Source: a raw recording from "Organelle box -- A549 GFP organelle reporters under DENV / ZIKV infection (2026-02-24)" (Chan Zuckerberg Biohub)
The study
Live human lung adenocarcinoma cells (A549), each well carrying one GFP-tagged organelle marker, were imaged in 3D every 6 h on a spinning-disk confocal microscope, either uninfected or infected with Dengue or Zika virus.

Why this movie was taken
It is one of 9 fields from the Zika well (D6) with the PEX3 marker; the same marker was filmed in a Dengue well (C6, 9 fields) and two uninfected wells (A6, B6, 17 fields). The collection pairs organelle reporters with label-free images across conditions; nobody chose this field for what it shows. Left: GFP-tagged PEX3, marking peroxisomes, as a maximum projection that may not span the full cell depth, reduced in size, gamma 0.7, fixed contrast; the brightest parts can saturate. Right: label-free phase of the same field, one plane only. Scale 0.352 µm per pixel. Four frames, at 0, 6, 12 and 18 h after the first; filming began a few hours after virus was added, and exact delay and dose are not given. No channel reports which cells are infected. Cells can move, divide or detach unseen between frames. Bleaching, drift and focus are not corrected. Fields of one well may overlap and are not independent replicates.

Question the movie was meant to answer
In a well given Zika virus, do the amount, brightness or distribution of the peroxisome marker, or the cells' number and shape, change over 18 h, or stay the same?

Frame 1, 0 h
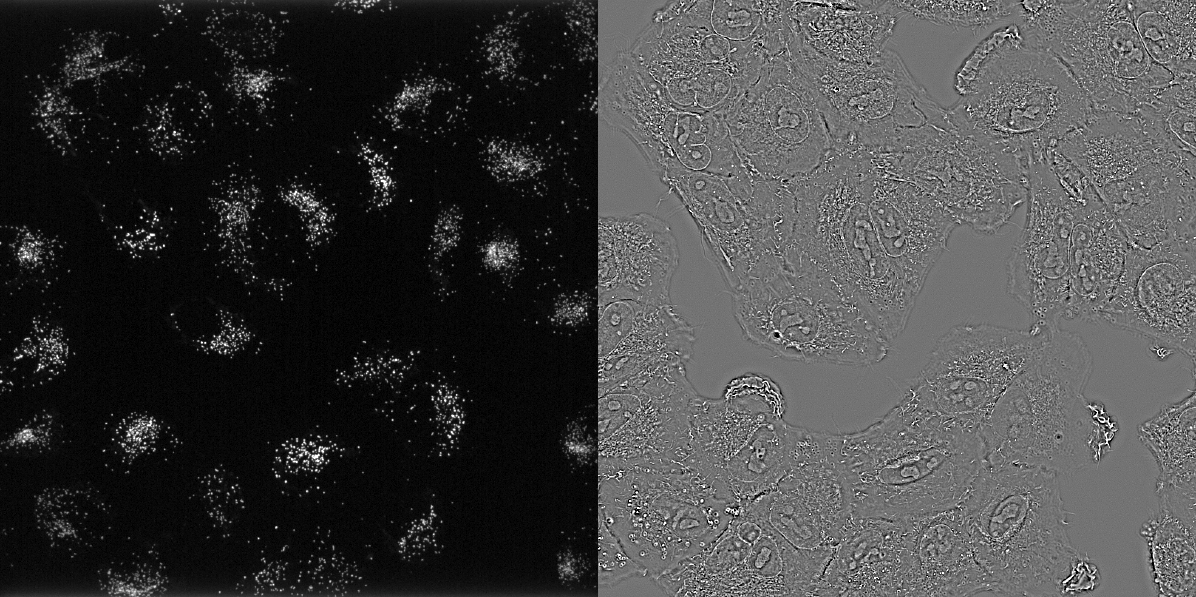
These A549 cells, a lung epithelial line, carry GFP on PEX3, a peroxisomal membrane protein that docks the chaperone PEX19 so that other membrane proteins can be inserted. Peroxisomes oxidise very-long-chain fatty acids, make ether-lipid precursors and break down peroxide. They also carry some of the antiviral adaptor MAVS, which helps switch on interferon. Zika replicates on remodelled ER membrane beside the nucleus. In other work Zika-infected cells lost peroxisomes and PEX3 protein, partly by 24 h and more by 48 h [PMC6678468]; capsid binds PEX19, but that binding is not required for the loss in A549 cells [PMC8874546]. The film asks whether anything similar develops here over 18 h.

At this first time point the cells look largely healthy. They lie flat in contacting islands with cell-free gaps. Nucleoli are clear, and most nuclei are smooth ovals, though a few are already deeply notched or lobed. The wrinkled bands at free cell edges are probably membrane ruffles of living cells; uninfected fields show them too. Peroxisomes are numerous, separate puncta, mostly gathered in a cap or crescent on one side of the nucleus with fewer scattered outward, as expected for organelles held along microtubules near their organising centre. Cells differ in how bright and how tightly clustered their peroxisomes are, which may reflect reporter level, cell shape or depth. Since infection is unmarked and virus was added hours ago, this is a starting reference, not an uninfected baseline.

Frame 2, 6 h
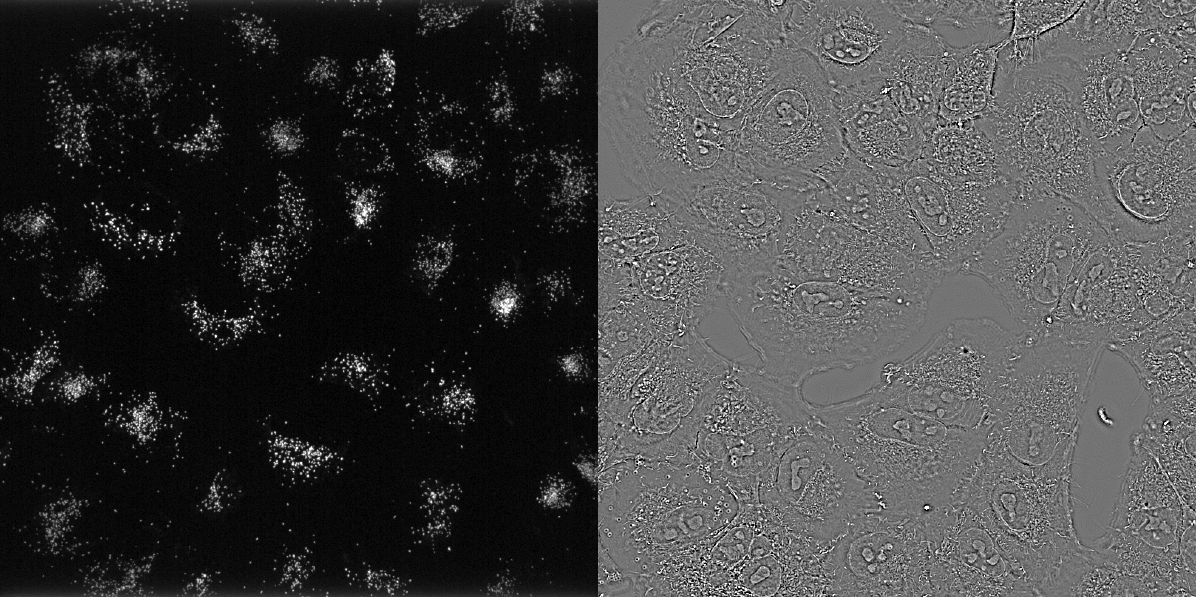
The A549 cells have spread and moved into the open space, so the islands now nearly join and only a few smooth-edged gaps remain; cell-free area has fallen from about 16% to 8% of the field. Broad, thin cell margins border these gaps, which fits active migration and spreading. More peroxisome clusters are in view, and division probably contributed, but cells entering the field could do the same and no mitosis was caught. The wrinkled edge ruffles are mostly gone as the margins flatten. One cell at the field's edge is raised, with a sharp border and fine retraction fibres, so it is pulling in or not yet spread.

Peroxisomes remain abundant, separate puncta, with no field-wide loss of PEX3 signal. Some cells hold them in tight caps and others in loose rings around the nucleus, probably because the organelles and their microtubule tracks rearrange as cells move and crowd. One small, thick cell has only a sparse peripheral ring. It lies against another small, thick cell with loosely spread puncta, so the two may be freshly divided daughters respreading; a single such cell does not show virus-driven depletion. Infected cells may be few, or any effect may come later.

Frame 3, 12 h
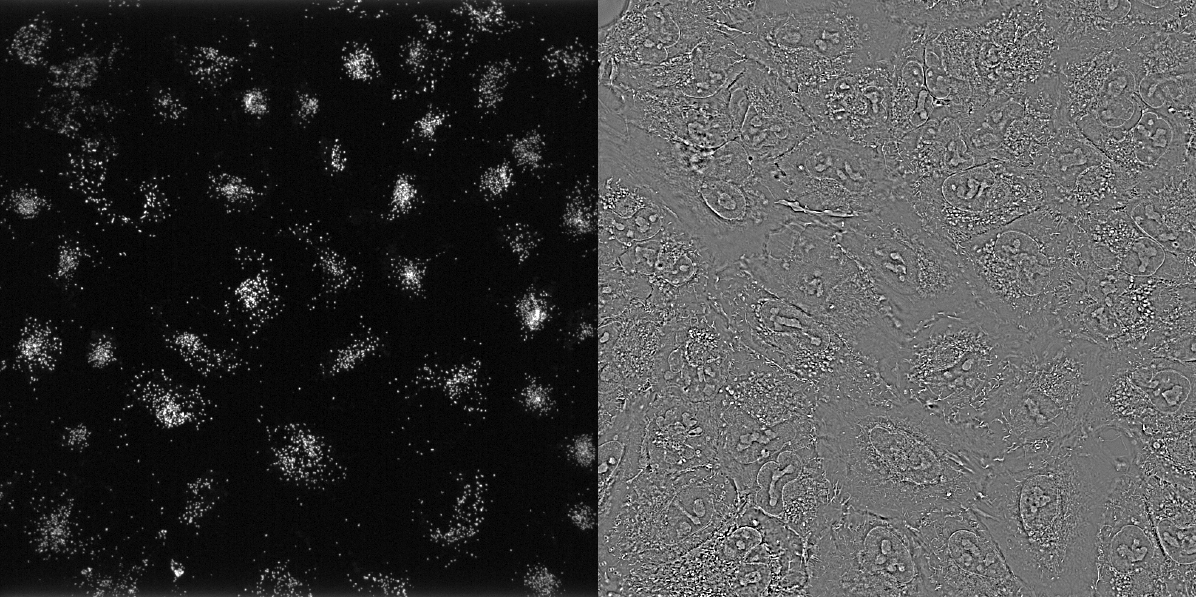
The A549 cells have nearly closed the sheet. The sharp-edged gaps of 6 h are mostly gone, and the smooth areas in their place are probably very thin cell margins that have spread across them. More nuclei and more peroxisome clusters are in view, so there is no net cell loss here, although division and cells moving in cannot be told apart at 6 h spacing. Two cells stand out: a blurred granular patch lies above the sheet, possibly a cell in trouble, and one cell with a lobed nucleus has a raised margin and a few bright PEX3 clumps.

PEX3 still marks abundant separate puncta. Many cells now gather them into compact clusters beside or within a notch of the nucleus, and open crescents and rings are fewer; a typical cluster's dense core covers about 60 µm², against about 100 µm² at 0 h. Crowding could do this by leaving less flat cytoplasm, but uninfected fields that filled in over the same time kept cores near 100 µm², so crowding alone is a weak explanation. Zika is a plausible cause: in other work on infected A549 cells its replication membranes gathered in one cluster at the microtubule-organising centre [PMC13288479], which could draw peroxisomes in. No infection marker tests this. Several nuclei are curved around the cluster, but such nuclei also occur in uninfected wells and were present earlier. Sparse cells remain a minority, so progressive peroxisome loss is not shown.

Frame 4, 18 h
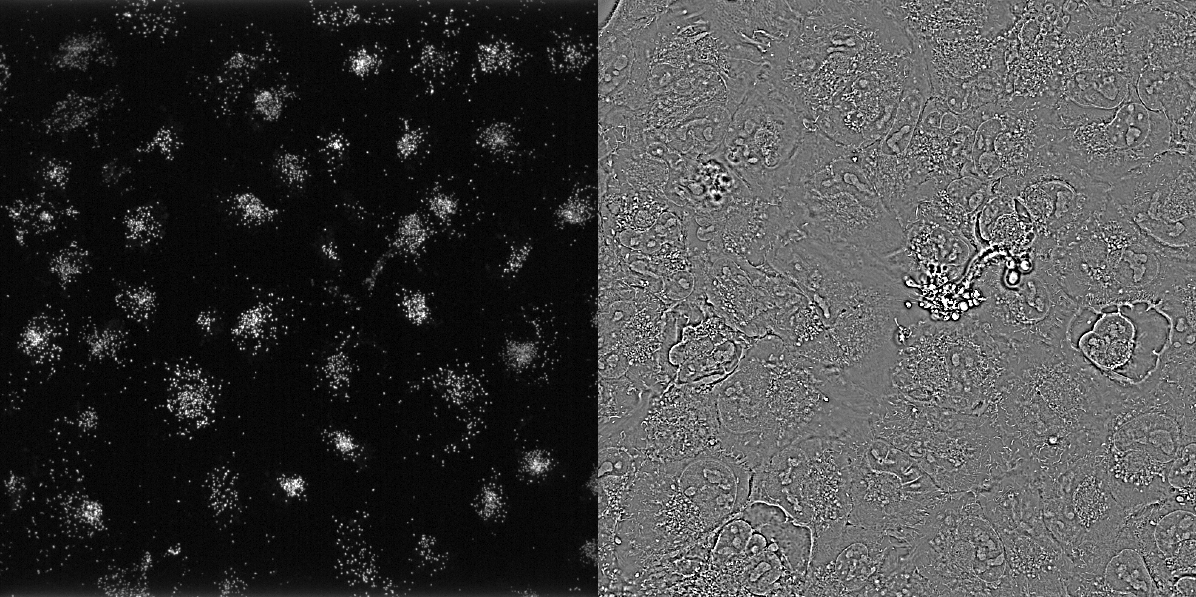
Death or severe injury is now clear in a few A549 cells, while most of the sheet stays attached and intact. Near the centre, a blebbed, fragmented body trails a curved stalk across its neighbours, and elsewhere a cell-sized body is coarse, dark and granular, close to where the blurred granular patch lay at 12 h. Both resemble apoptotic remains, though the central debris could have drifted in. The stalk carries a train of dim PEX3 puncta that leads to a rounded cell with a dense cluster, and the granular body holds a few dim puncta, so peroxisomes are sparse or out of focus there rather than absent.

A few other cells have sharply outlined, raised borders, including the lobed-nucleus cell already raised at 12 h. One rounded cell lies inside a ring-like margin, its hazy peroxisome cluster partly surrounded by an arc of separate puncta. It may be retracting, sitting on a neighbour or being engulfed.

Surviving cells keep abundant puncta, so no general peroxisome loss is evident, but their clusters have become rounder as well as small: the typical short-to-long axis ratio is about 0.84, against 0.72 at 12 h and 0.61 at 0 h. Uninfected fields at 18 h keep larger, less round clusters (about 90 µm² and 0.73, against 56 µm² here) and show no comparable granular or blebbed bodies, whereas another field of this Zika well shows both changes. That fits an effect of infection, but fields of one well are not independent and no marker shows which cells are infected.

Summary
PEX3 sits in the peroxisomal membrane and helps insert other membrane proteins there. Peroxisomes handle lipids and peroxide, carry some antiviral MAVS, and are distributed largely along microtubules. At 0 h the A549 cells form flat islands separated by open gaps, with abundant separate peroxisomes, mostly in a cap or crescent beside the nucleus. By 6 h the cells have spread and the islands nearly join. Peroxisomes remain plentiful, in tight caps, loose rings or arcs. By 12 h the sheet is almost closed, with more nuclei and more peroxisome clusters, through division, arrival from outside the field or both, and many clusters have become compact beside the nucleus. At 18 h most cells remain attached with abundant puncta and the clusters are rounder still, but a blebbed body with a curved stalk and a dark granular body, probably foreshadowed by a granular patch at 12 h, suggest local death, and a few cells have raised, sharply outlined borders. Peroxisomes stay numerous in the living sheet throughout while their arrangement tightens.

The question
The movie answers this partly. Cell number in view rises from 0 to 12 h and does not clearly fall at 18 h. Cells change from spread islands to a crowded sheet, and a few look dead or rounded at 18 h. The marker is not lost: detected puncta rise from about 1,870 to 2,120 and total signal by about a fifth. Signal per cluster falls by about a quarter, but clusters only approximate cells, overlapping puncta merge, and another field of the well shows no such fall, so depletion is not established. Distribution changes most: the typical cluster core shrinks from about 104 to 56 µm² and its axis ratio rises from 0.61 to 0.84. A second field of the same Zika well does the same (105 to 68 µm², 0.53 to 0.79), while three uninfected fields that crowd similarly stay near 90 µm² and 0.73 at 18 h, as does one Dengue field at about 83 µm² and 0.74. This fits an effect of Zika more than of crowding, but it rests on a few fields from single wells, the Zika fields started slightly larger, and no channel shows infection, so the cause is not proven. Other work saw clear peroxisome loss mainly by 48 h [PMC6678468], so this film may end too early for it.

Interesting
First, peroxisome clusters become small and round in both Zika fields examined but not in uninfected ones. In infected A549 cells, Zika replication membranes gathered on one side of the nucleus in about 80% of cells by 24 h, within a microtubule-dependent, aggresome-like cluster [PMC13288479]; peroxisomes may be drawn to the same place. Confidence is good in the change, moderate that it is Zika-related. Staining for double-stranded RNA or NS3 and for vimentin, scored cell by cell with replicate wells, would test it.

Second, at 18 h a rounded cell lies within a ring-like margin, and its hazy peroxisome cluster is partly flanked by an arc of separate puncta. The arc could be a host cell's peroxisomes displaced around an engulfed neighbour, the rounded cell's own thin margin, or a cell underneath. Confidence is low. The full 3D stack with a membrane dye, and LAMP1 to show lysosomal digestion, would separate these.

Third, nuclei curve around the peroxisome cluster from 6 h onward, but notched and curved nuclei are also common in uninfected wells, so nuclear shape alone does not point to Zika. At 18 h the blebbed body's stalk and the granular body keep only dim puncta. Peroxisome membranes may break down during death, or focus and scatter may dim them; confidence in the mechanism is low. Faster imaging with a caspase reporter and a peroxisomal matrix marker would show the order.

